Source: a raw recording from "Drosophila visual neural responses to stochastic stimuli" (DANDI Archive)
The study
The authors altered ion channel expression in single cell types of the fly motion-detection circuit and imaged the optic lobe by two-photon microscopy, to ask how input timing relates to the speed tuning of direction-selective T4 (light edges) and T5 (dark edges) cells. T4 receives inhibition from Mi4 and the amacrine cell CT1.

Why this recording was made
It is one of many, from flies with manipulated cell types and from genetic controls. This living female carries RNAi against the calcium channel cacophony in CT1; T4 and T5 express GCaMP6f, which brightens as calcium rises. Left panel: fluorescence, fixed contrast. Right panel: dF/F against each pixel's 25th percentile in this clip, from -31.8% (black) to +508.3% (white), dim pixels damped. The clip covers 0 to 59.69 s (195 frames, 4 raw frames averaged in each), the start of a much longer recording; times assume the stated 13 Hz, though the series header says 3 Hz. The session included isolated bars, but stimulus type and times in this clip are not stored. Frames appear already motion-corrected, so margins and jumps can occur; stripes or uniform flicker are probably stray stimulus light. Scale and orientation are unknown. It was not chosen for its content and may be uneventful.

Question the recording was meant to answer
How do T4 and T5 cells respond to visual stimuli when cacophony is targeted in CT1?

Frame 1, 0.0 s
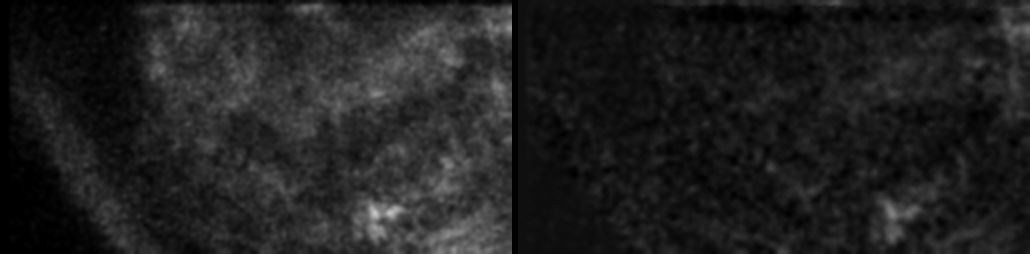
T4 and T5 cells compute the direction of visual motion in the fly's optic lobe. T4 dendrites in medulla layer 10 collect light-edge signals and T5 dendrites in lobula layer 1 collect dark-edge signals; both send axons to the lobula plate, sorted into four layers by preferred direction. Each dendrite compares inputs from neighbouring points in space that arrive with different timing, so motion one way excites it more than the other. CT1, a single large GABAergic amacrine cell with nearly independent terminals in each column, contributes delayed inhibition to the side of both T4 and T5 dendrites from which non-preferred motion approaches [PMC7069908]. Cacophony supplies the calcium entry that triggers synaptic release, so its knockdown should weaken CT1's output and perhaps alter T4/T5 speed tuning; this movie cannot show how effective it was.

At the start most of the labelled neuropil is near its low calcium level: GCaMP6f faintly outlines broad bands of T4/T5 processes, but dF/F across them is mostly near zero. One small, branched patch in the more strongly labelled neuropil is already elevated, as is a weaker area at the field margin farthest from the separate band at the tissue edge; that band itself is at rest. The active sites probably belong to a few local terminals or dendrites, active either spontaneously or in response to a stimulus. Without a known orientation, I cannot assign the bands to medulla, lobula or lobula plate.

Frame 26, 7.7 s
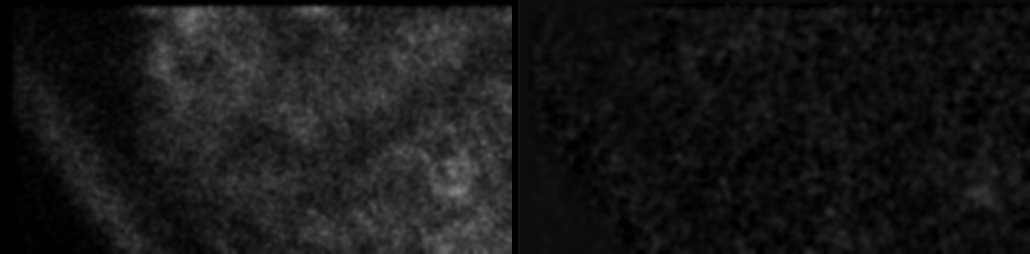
The T4/T5 processes that were active at the start return to low calcium, and most of the labelled neuropil stays quiet. The branched patch loses nearly half its signal within 0.3 s and the rest by about 0.6 s. The area at the field margin first brightens, with compact arbors strongest at 0.3–0.6 s, and then fades to near baseline by 2.5 s. GCaMP6f usually decays within a fraction of a second to about a second, so the patch's loss fits calcium clearance after a brief local event, whereas the margin arbors probably had later or longer input. A small tissue shift after the first frame could also have contributed to the patch's loss, and the durations depend on the uncertain frame rate.

A weak site deeper in the neuropil is slightly elevated at 1.5–2.2 s. By 7.4–7.7 s a different small site shows a weak dF/F rise. It coincides with a rounded, ring-like profile that was already faintly visible, so existing labelled processes, perhaps one terminal cluster, probably gained calcium. A slight focus change remains possible. None of these events spreads to neighbouring columns, so nothing here resembles a moving edge sweeping the array, and the effect of CT1 knockdown cannot be judged.

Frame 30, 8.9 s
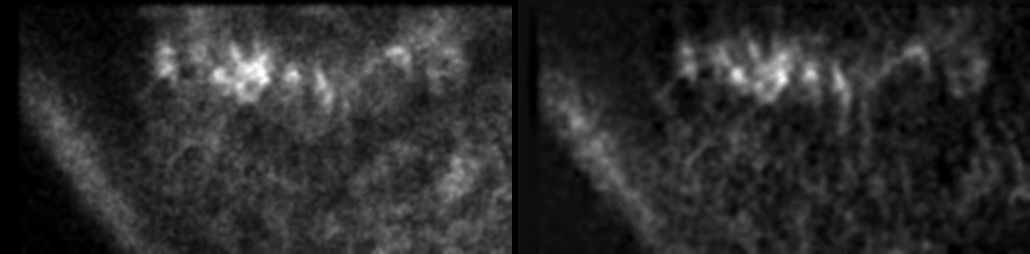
A row of neighbouring T4/T5 arbors takes up calcium together, the first strong, multi-site response in this movie. The band at the tissue edge begins to rise by 8.3 s, along with a small branched process beside it. By 8.6 s discrete patches light up in the nearer part of the row, and by 8.9 s these are brighter and weaker patches have joined toward its far end. The separate, column-like patches within one narrow stratum suggest that several cells sharing a layer are depolarised and opening calcium channels, as a bar or edge crossing their receptive fields would do.

The sequence along the row could reflect stimulus motion, but stronger responses crossing threshold sooner would look the same. Tissue movement probably contributes: the ring-like profile is lost and thin branches come into view, so its weak rise at 7.7 s may have been partly a focus change. Without stimulus timing or controls, none of this can be attributed to CT1 knockdown.

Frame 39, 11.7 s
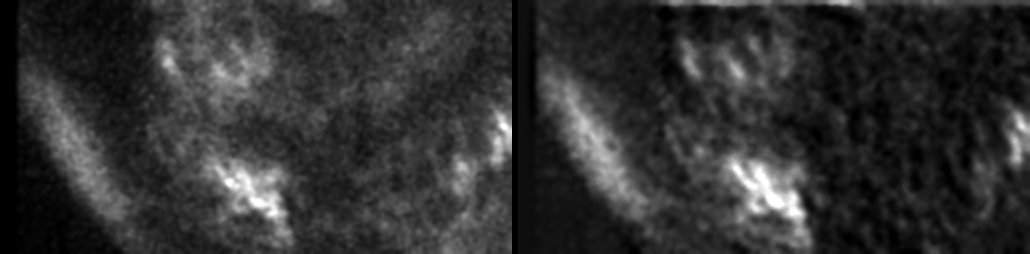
Activity passes between groups of T4/T5 arbors, as expected if a stimulus crosses a retinotopic map. The middle of the row is strongest around 9.2 s. Both of its ends, the arbor nearest the tissue-edge band and the far group, peak later, at about 9.8 s, and the far group fades by 10.8 s. The different peak times weaken the threshold explanation I offered earlier, but a spread toward both ends does not define one direction of motion. A second group deeper in the neuropil, on the opposite side, is strong by 9.8 s, and its peak then moves along the group until 11.1 s. Different groups could be different direction layers, or dendrites and axon terminals, but I cannot tell which. Individual sites stay above half their peak for nearly two seconds, so the drive is prolonged.

The nearest arbor of the row brightens again, peaking at 11.1 s and still strong at 11.4 s. At 11.7 s its neighbours in the row rise again, a previously weak deep cluster becomes intensely bright, and the tissue-edge band brightens too. These sites probably receive a second, separate visual input that begins at this end of the map. The tissue also shifts, so a focus change may have exaggerated the sudden brightness. CT1's contribution remains untestable here.

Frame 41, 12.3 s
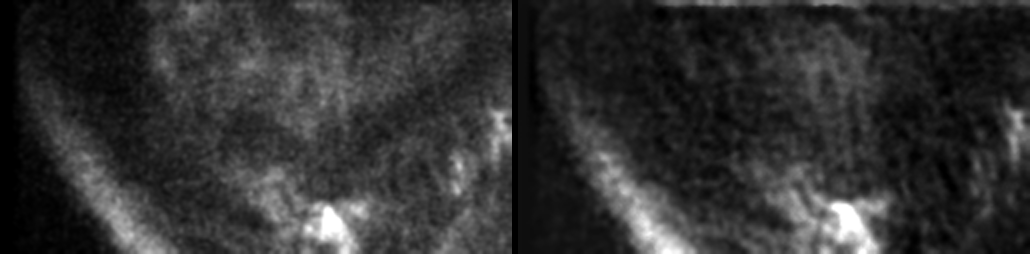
A wave of calcium entry now travels through at least two groups of T4/T5 processes together, as expected if one moving edge or bar drives neighbouring columns in turn. In the intense cluster, the processes active at 11.7 s dim over the next 0.6 s, while an adjacent patch that was quiet joins at 12.0 s and dominates by 12.3 s. Along the tissue-edge band the calcium peak moves the same way. The upper group also loses its discrete active patches, leaving only a weak, diffuse rise farther along.

The bright arbors on the opposite side stay nearly in place, and the edge band keeps its course while its peak moves along it. This makes bulk tissue movement or a focus change a less likely cause than I suggested at 11.7 s. Parallel travel probably reflects matching retinotopic maps, perhaps in different layers. The rapid dimming fits brief input per column followed by calcium clearance, but it cannot reveal how much inhibition CT1 still provides.

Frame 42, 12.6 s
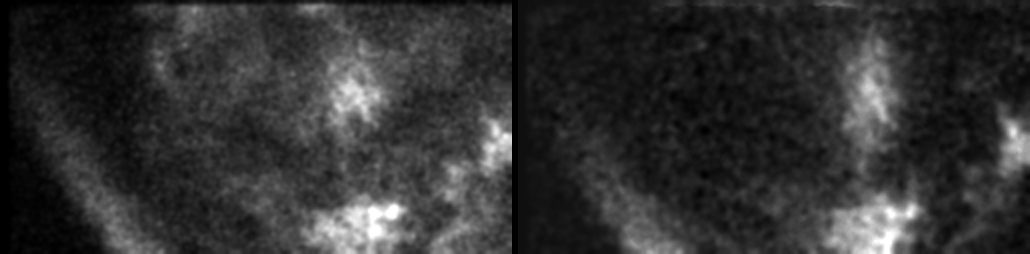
The wave of calcium entry reaches new T4/T5 processes in the upper group, where the weak, diffuse rise of 12.3 s is replaced by a strong, elongated patch slightly farther along. A faint trail of activity runs from it toward the intense cluster, whose own activity has moved the same way: the dominant patch dims while neighbouring processes brighten, with two small hot spots at the leading side. All three groups have therefore taken part in the wave, as expected if one edge or bar drives matching positions in several retinotopic maps. The narrow active strip might be processes sharing a column or a line of columns along the stimulus.

The tissue-edge band loses much of its signal, either because calcium is clearing or because its peak has travelled out of view. The arbors on the opposite side are displaced slightly, so a small tissue shift may exaggerate this speed, but it would not readily explain brightening and dimming in separate groups. CT1's contribution is still untestable.

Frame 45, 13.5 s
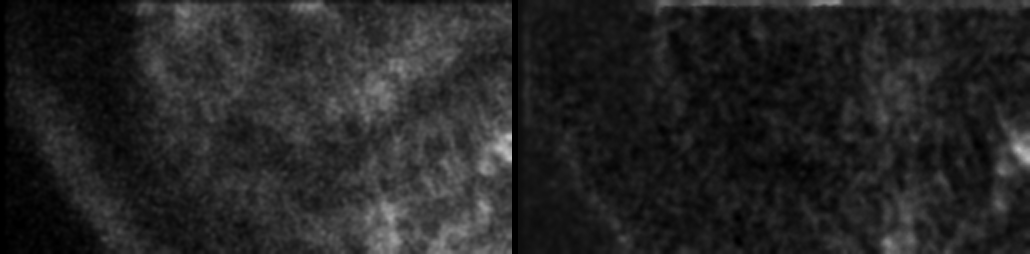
The wave of calcium entry ends, and most T4/T5 processes return toward resting calcium. At 12.9 s it takes a last step: the intense cluster's activity narrows onto its leading side, where very bright spots surround a dark core, perhaps an inactive or unlabelled profile. The upper group is still strong and looks more branched. Both then dim together by 13.2 s and are nearly at baseline by 13.5 s, with no strong activity in the next neighbours, so the stimulus has probably stopped or left their receptive fields.

This fall within about 0.6 s fits calcium clearance and GCaMP6f decay, if the 13 Hz timing is right. Tissue displacement at 13.5 s may exaggerate the last step, but the dimming started earlier and the resting bands remain visible.

The arbors on the opposite side dim but stay elevated, and a thin process leading toward them is active until 13.2 s, suggesting later or longer input there. The decay says nothing specific about CT1 inhibition.

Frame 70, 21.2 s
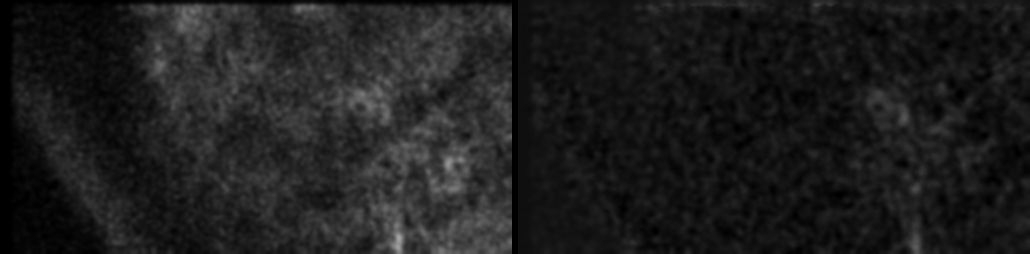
The T4/T5 population settles into a mostly quiet state, broken by weaker local responses. The arbors on the opposite side lose most of their raised calcium by 14.8 s, when a bright strip at the nearby field margin is active instead; this is weak by 16.0 s. At 15.7–16.3 s the middle of the tissue-edge band and a small cluster deeper in the neuropil rise together, the band to about 60% dF/F. They occupy roughly the same positions that were active together in the wave at about 12.0 s, which suggests shared visual drive to matching map positions. No travelling peak or strong recruitment of neighbours is evident, so a weaker or less favourable stimulus, or spontaneous input, could explain it. The band declines unevenly and rises slightly again near 19.1 s.

At 16.3–16.9 s a ring of processes with a thin stalk stands out on the opposite side in both raw fluorescence and dF/F, then fades by about 18.8 s. It could be an arbor gaining calcium around an unlabelled core, although focus may help to reveal it. By 21.2 s another faint, rounded profile and a thin process are slightly elevated. Because fine structure also changes across the resting neuropil, a focus shift is as likely as calcium entry there. The low resting signal shows no sustained T4/T5 activation, but it says nothing about CT1's remaining inhibition.

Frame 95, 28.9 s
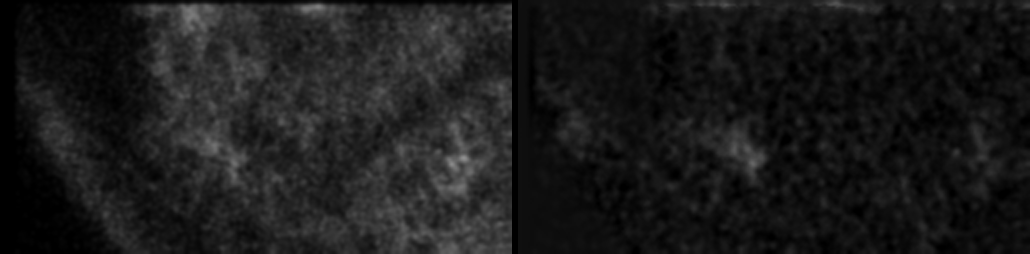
The T4/T5 population becomes active again, and another wave of calcium entry crosses it. The arbors on the opposite side rise first, in several separate patches by 22.2 s, and stay elevated beyond 24 s. At 23.1 s a short process near the tissue-edge side begins to brighten and is intense by 23.4 s. The peak then moves along a narrow strip and on through successive neighbours, reaching a compact cluster near the field margin at 24.9 s that fades by 25.5 s. A faint site deeper than the upper row joins at 24.0–24.6 s. The resting bands do not travel with the peak, so sequential calcium entry explains it better than movement. The wave runs the same way as that of 11.7–12.9 s, about 12 s later, and each strong site is again active for only about 0.6 s, so a stimulus probably moved in the same direction again.

This time the tissue-edge band stays near baseline. If that band holds the dendrites of only one cell type, perhaps T4 in medulla layer 10, the two passes could have been light and dark edges, but this is a guess.

An elongated group on the opposite side responds at 26.8–28.0 s. At 28.6 s a deep cluster and part of the tissue-edge band rise together briefly. Both lie closer than the 16.0 s pair to the end where the first wave began, as expected if the two structures carry matching maps. CT1's effect remains untestable.

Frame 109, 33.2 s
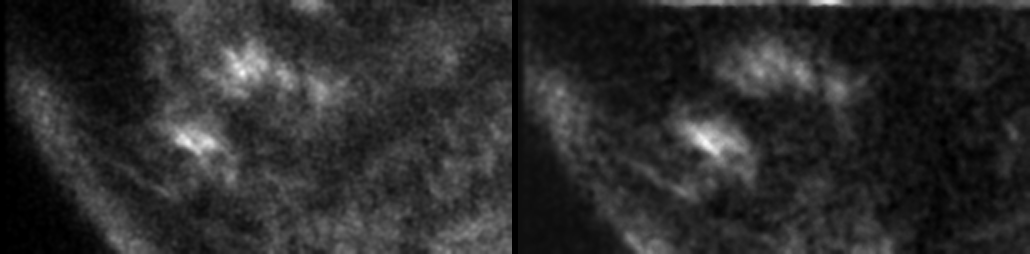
The T4/T5 population goes quiet, then several groups respond strongly in sequence. The deep cluster and tissue-edge band lose their weak signal by 29.5 s. A small site and a patch at the field margin are slightly elevated at 30.5–31.1 s, but recruit no neighbours. At 31.4–31.7 s the cluster and edge band start to rise together, and by 32.6 s both are clearly active, along with thin processes between them. By 33.2 s the cluster's strongest calcium has passed from a rounded site to an adjacent elongated process, and a separate upper row of arbors has lit up within about 0.6 s. The edge band followed by the row recalls the opening at 8.3–8.9 s, about 24 s earlier.

This repeated pairing of deep clusters and edge band, and the later recruitment of another group, favour repeated visual drive to linked map positions, perhaps dendrites and terminals of some of the same cells. Tissue shift and refocusing probably contribute to the cluster's displacement and the thin processes' visibility, but hardly explain the row's selective brightening. CT1's remaining influence is still untestable.

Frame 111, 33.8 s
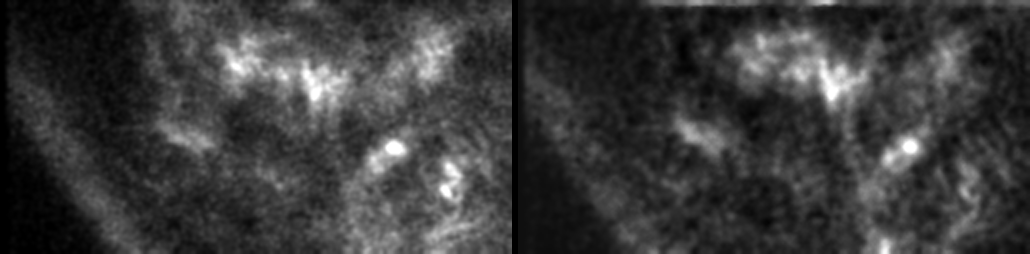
Calcium entry moves on from the deep cluster and tissue-edge band to the upper row, then to T4/T5 processes on the opposite side. The cluster dims steadily and the edge band fades, while the row's farther end becomes a strong, V-shaped arbor by 33.5 s and stays bright at 33.8 s. Its nearer arbors remain active, so the response expands along the row rather than simply shifting. Successive input to neighbouring columns, as from a moving bar or edge, fits this order best.

A separate group beyond the row joins by 33.5 s. A small round site on the opposite side, faint at 33.5 s, is intense by 33.8 s along with an adjoining process, perhaps a swollen terminal or a neurite seen end-on. Focus movement clearly contributes here: thin processes and puncta change between frames, and a newly bright neighbouring profile shows only modest dF/F. The row's steadier position makes its calcium rise more convincing. CT1's contribution remains unresolved.

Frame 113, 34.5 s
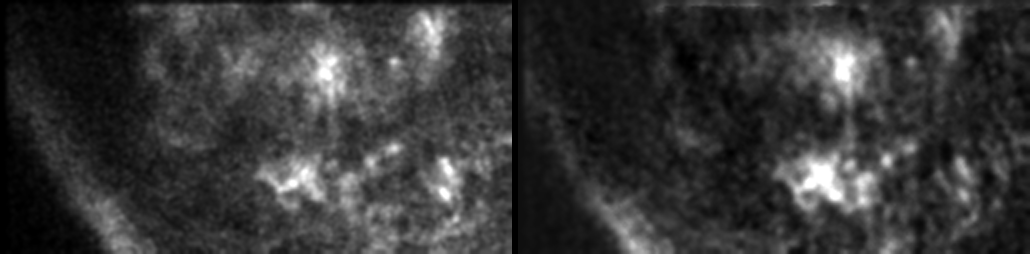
A wave of calcium entry runs along the T4/T5 processes on the opposite side. The intense round site of 33.8 s dims, while a larger neighbour along the same chain becomes very bright at 34.2 s. By 34.5 s the peak has passed to a broad, branched group farther along. The chain's small swellings stay nearly in place as they dim, so successive input to neighbouring processes explains this better than tissue shift.

Meanwhile the upper row loses calcium from its near end, and its response narrows to one compact arbor at the far end. Having expanded along the row, activity now withdraws in the same order, strengthening the moving-stimulus reading, although a focus change probably sharpens this arbor. A thin process extends from it toward the branched group, perhaps a neurite linking two compartments of one cell, but continuity is unproven.

The tissue-edge band brightens again at 34.5 s, suggesting renewed input, while the deep cluster continues to fade. CT1's effect remains untestable.

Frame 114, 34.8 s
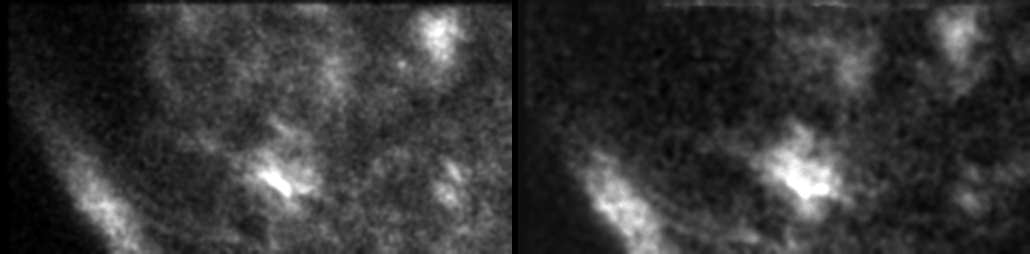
The wave of calcium entry continues along the T4/T5 processes on the opposite side, while the upper row finishes its response. The branched group stays intense, but its activity shifts toward the tissue edge, takes in an adjoining oblique process, and leaves the chain's swellings nearly at baseline. Neighbouring landmarks move slightly the other way, so tissue displacement does not explain this advance.

The tissue-edge band brightens strongly over a longer stretch, confirming the renewed input suspected at 34.5 s. A patch near the field margin, on the far side of the upper row, also gains calcium. Several groups are therefore driven at once, probably as a stimulus reaches matching positions in several maps.

The row's compact arbor falls to a weak, diffuse signal within 0.3 s, and its thin process disappears. Calcium clearance probably combines with a focus change here, because fine detail softens nearby. The proposed link between compartments therefore gains no support, and CT1's effect remains untestable.

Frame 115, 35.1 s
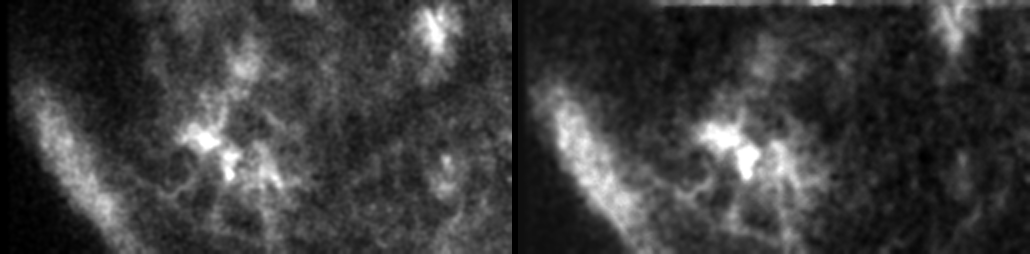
The wave of calcium entry moves on through the branched group of T4/T5 processes toward the tissue edge. The processes that were brightest at 34.8 s dim but stay elevated, while two compact sites on the leading side become intense. The tissue-edge band's peak travels along the band in step, having begun at the end where the 11.7–12.9 s wave finished. Nearby landmarks shift only slightly, so displacement cannot account for the advance. This wave therefore runs opposite to the first one through both structures, as expected if a bar or edge now crosses the same retinotopic maps the other way.

The upper row takes part too. Its middle arbors are fading while those nearer the tissue edge rise again, from about 40% to 115% dF/F in 0.3 s, with a dim trail to the new hot spots. The row had been filled in the other order during the first wave.

Fine branches also emerge around the trailing group. Calcium may be filling thin neurites, but a sharper focus probably contributes, since detail appears across the surrounding neuropil at the same time. The field-margin patch stays active, so input there continues or its calcium clears slowly. CT1's effect remains untestable.

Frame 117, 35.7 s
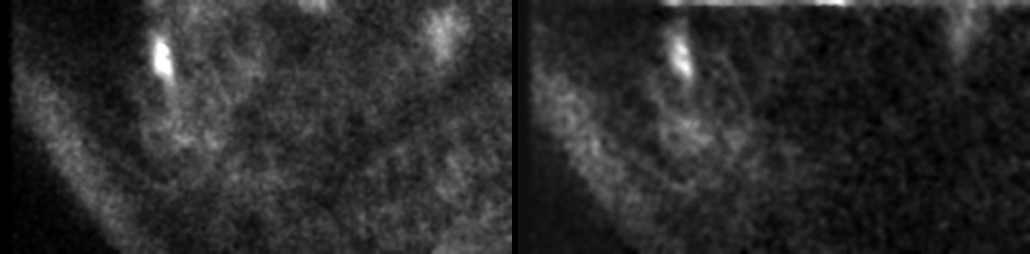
The wave of calcium entry leaves the branched group of T4/T5 processes and reaches the last arbor of the upper row. By 35.4 s the two intense sites have given way to a weaker ridge, slightly farther toward the tissue edge, and by 35.7 s only a low, diffuse signal remains. The tissue-edge band loses about half its calcium signal over the same 0.6 s, again matching the branched group, as expected if the stimulus leaves their receptive fields. Focus change probably exaggerates the first drop, because the trailing fine branches vanish while the whole neuropil softens.

By 35.7 s a compact, elongated arbor at the near end of the row is intense, at about 230% dF/F, where it was near 40% 0.3 s earlier. It is the arbor that led the row at 11.1–11.4 s, before the first wave, so it is now recruited last rather than first. A dim tail points back toward the fading group. The reversed order makes this a likely next step of the wave, rather than an unrelated input or a process moving into focus.

The field-margin patch fades more slowly, suggesting that its input lasted longer. CT1's effect remains untestable.

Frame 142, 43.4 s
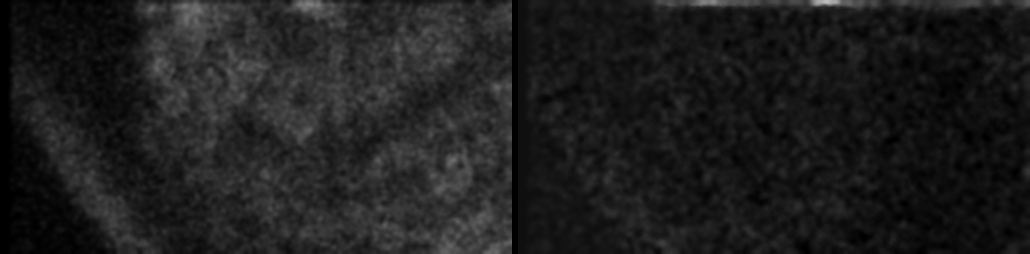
The T4/T5 population recovers from the wave, gives one further local response, and then returns to rest. The near-end arbor of the row stays bright at 36.0 s, then loses more than half its signal by 36.3 s. By 36.9 s it, the branched group and most other groups are near baseline, as expected once input stops and calcium is cleared. No neighbour ahead becomes active, so the wave probably ended there.

At 37.2–37.8 s three sites respond together. The field-margin patch had fallen to about 20% dF/F by 36.6 s and now rises again to about 90%, while two compact sites on the opposite side become strongly active. All are bright in raw fluorescence, keep their positions and fade by 38.5 s, so renewed calcium entry is likelier than a focus change. The patch's long activity is therefore at least two responses, not one slow decay.

At 38.8–39.1 s one end of the tissue-edge band and a deep cluster rise weakly, another instance of paired drive. The band stays elevated, at roughly 40–60%, until about 41 s, joined at 40.9 s by fine processes near the branched group's last position, but no peak travels. By 43.4 s only the band retains a small signal, near 30%, so the strong responses left little sustained calcium elevation; CT1's effect remains untestable.

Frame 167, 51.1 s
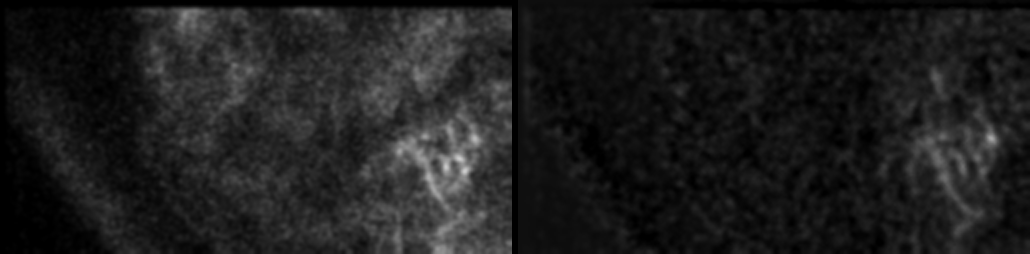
The T4/T5 population rests until 45.8 s, then another wave of calcium entry crosses it. At 46.2 s the far part of the upper row lights up. By 46.5 s a compact site and an oblique process below it are strongly active too, forming with the row a curved front across several layers. The front reaches neighbours nearer the tissue edge by 46.8 s and a curved strip of deeper processes by 47.1–47.4 s, and has largely faded by 48.0 s. Its direction is opposite to the wave at 23.4–24.9 s and the same as at 34.5–35.7 s, so the stimulus probably swept this way again. The tissue-edge band stays silent, as at 23.4–24.9 s, which again suggests that some passes drive a cell type or compartment the band lacks.

One compact site between the row and the strip, which was weakly active at 24.0–24.6 s, outlasts the front and fades through 49.8 s, perhaps because its input lasts longer or its calcium clears more slowly.

From 49.2 s the side away from the tissue edge becomes active, strongest near 50.5 s, with thin, branching processes that stand out until 51.1 s. Many of the same arbors responded at 22.2 s, so similar visual drive is plausible. Focus or tissue shift also contributes: the field margin moves and fine structure emerges. CT1's effect remains untestable.

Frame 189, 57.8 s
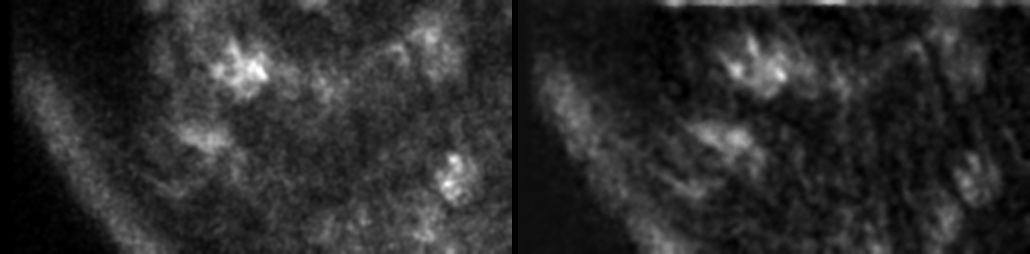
The T4/T5 population falls quiet, then several separated groups take up calcium in its broadest response since the wave at 34–35 s. The branching arbor active at 51.1 s narrows to a compact site by 52.3 s and leaves only a trace by 53.2 s. Calcium clearance fits, though the tissue also shifts back, so some fine branches may simply have left focus. From 54.5 to 56.6 s almost nothing is active except two tiny sites on the opposite side.

At 56.9 s one end of the tissue-edge band rises alone. By 57.2 s a longer stretch of the band is active, with a deep cluster and a thin process between them; by 57.5 s the upper row has joined, and by 57.8 s the compact group on the opposite side. Recruitment in this order, starting at the same end of the band, resembles the opening at 8.3–8.9 s, and the deep cluster followed by the row recalls 32.6–33.2 s. Broad openings thus come about 24 s apart, which favours a repeated visual stimulus acting on several retinotopic maps. Tissue movement contributes at 57.2–57.5 s, and the compact opposite group, bright in raw fluorescence, still has a moderate dF/F. The quiet-to-active contrast cannot show how much CT1 inhibition remains.

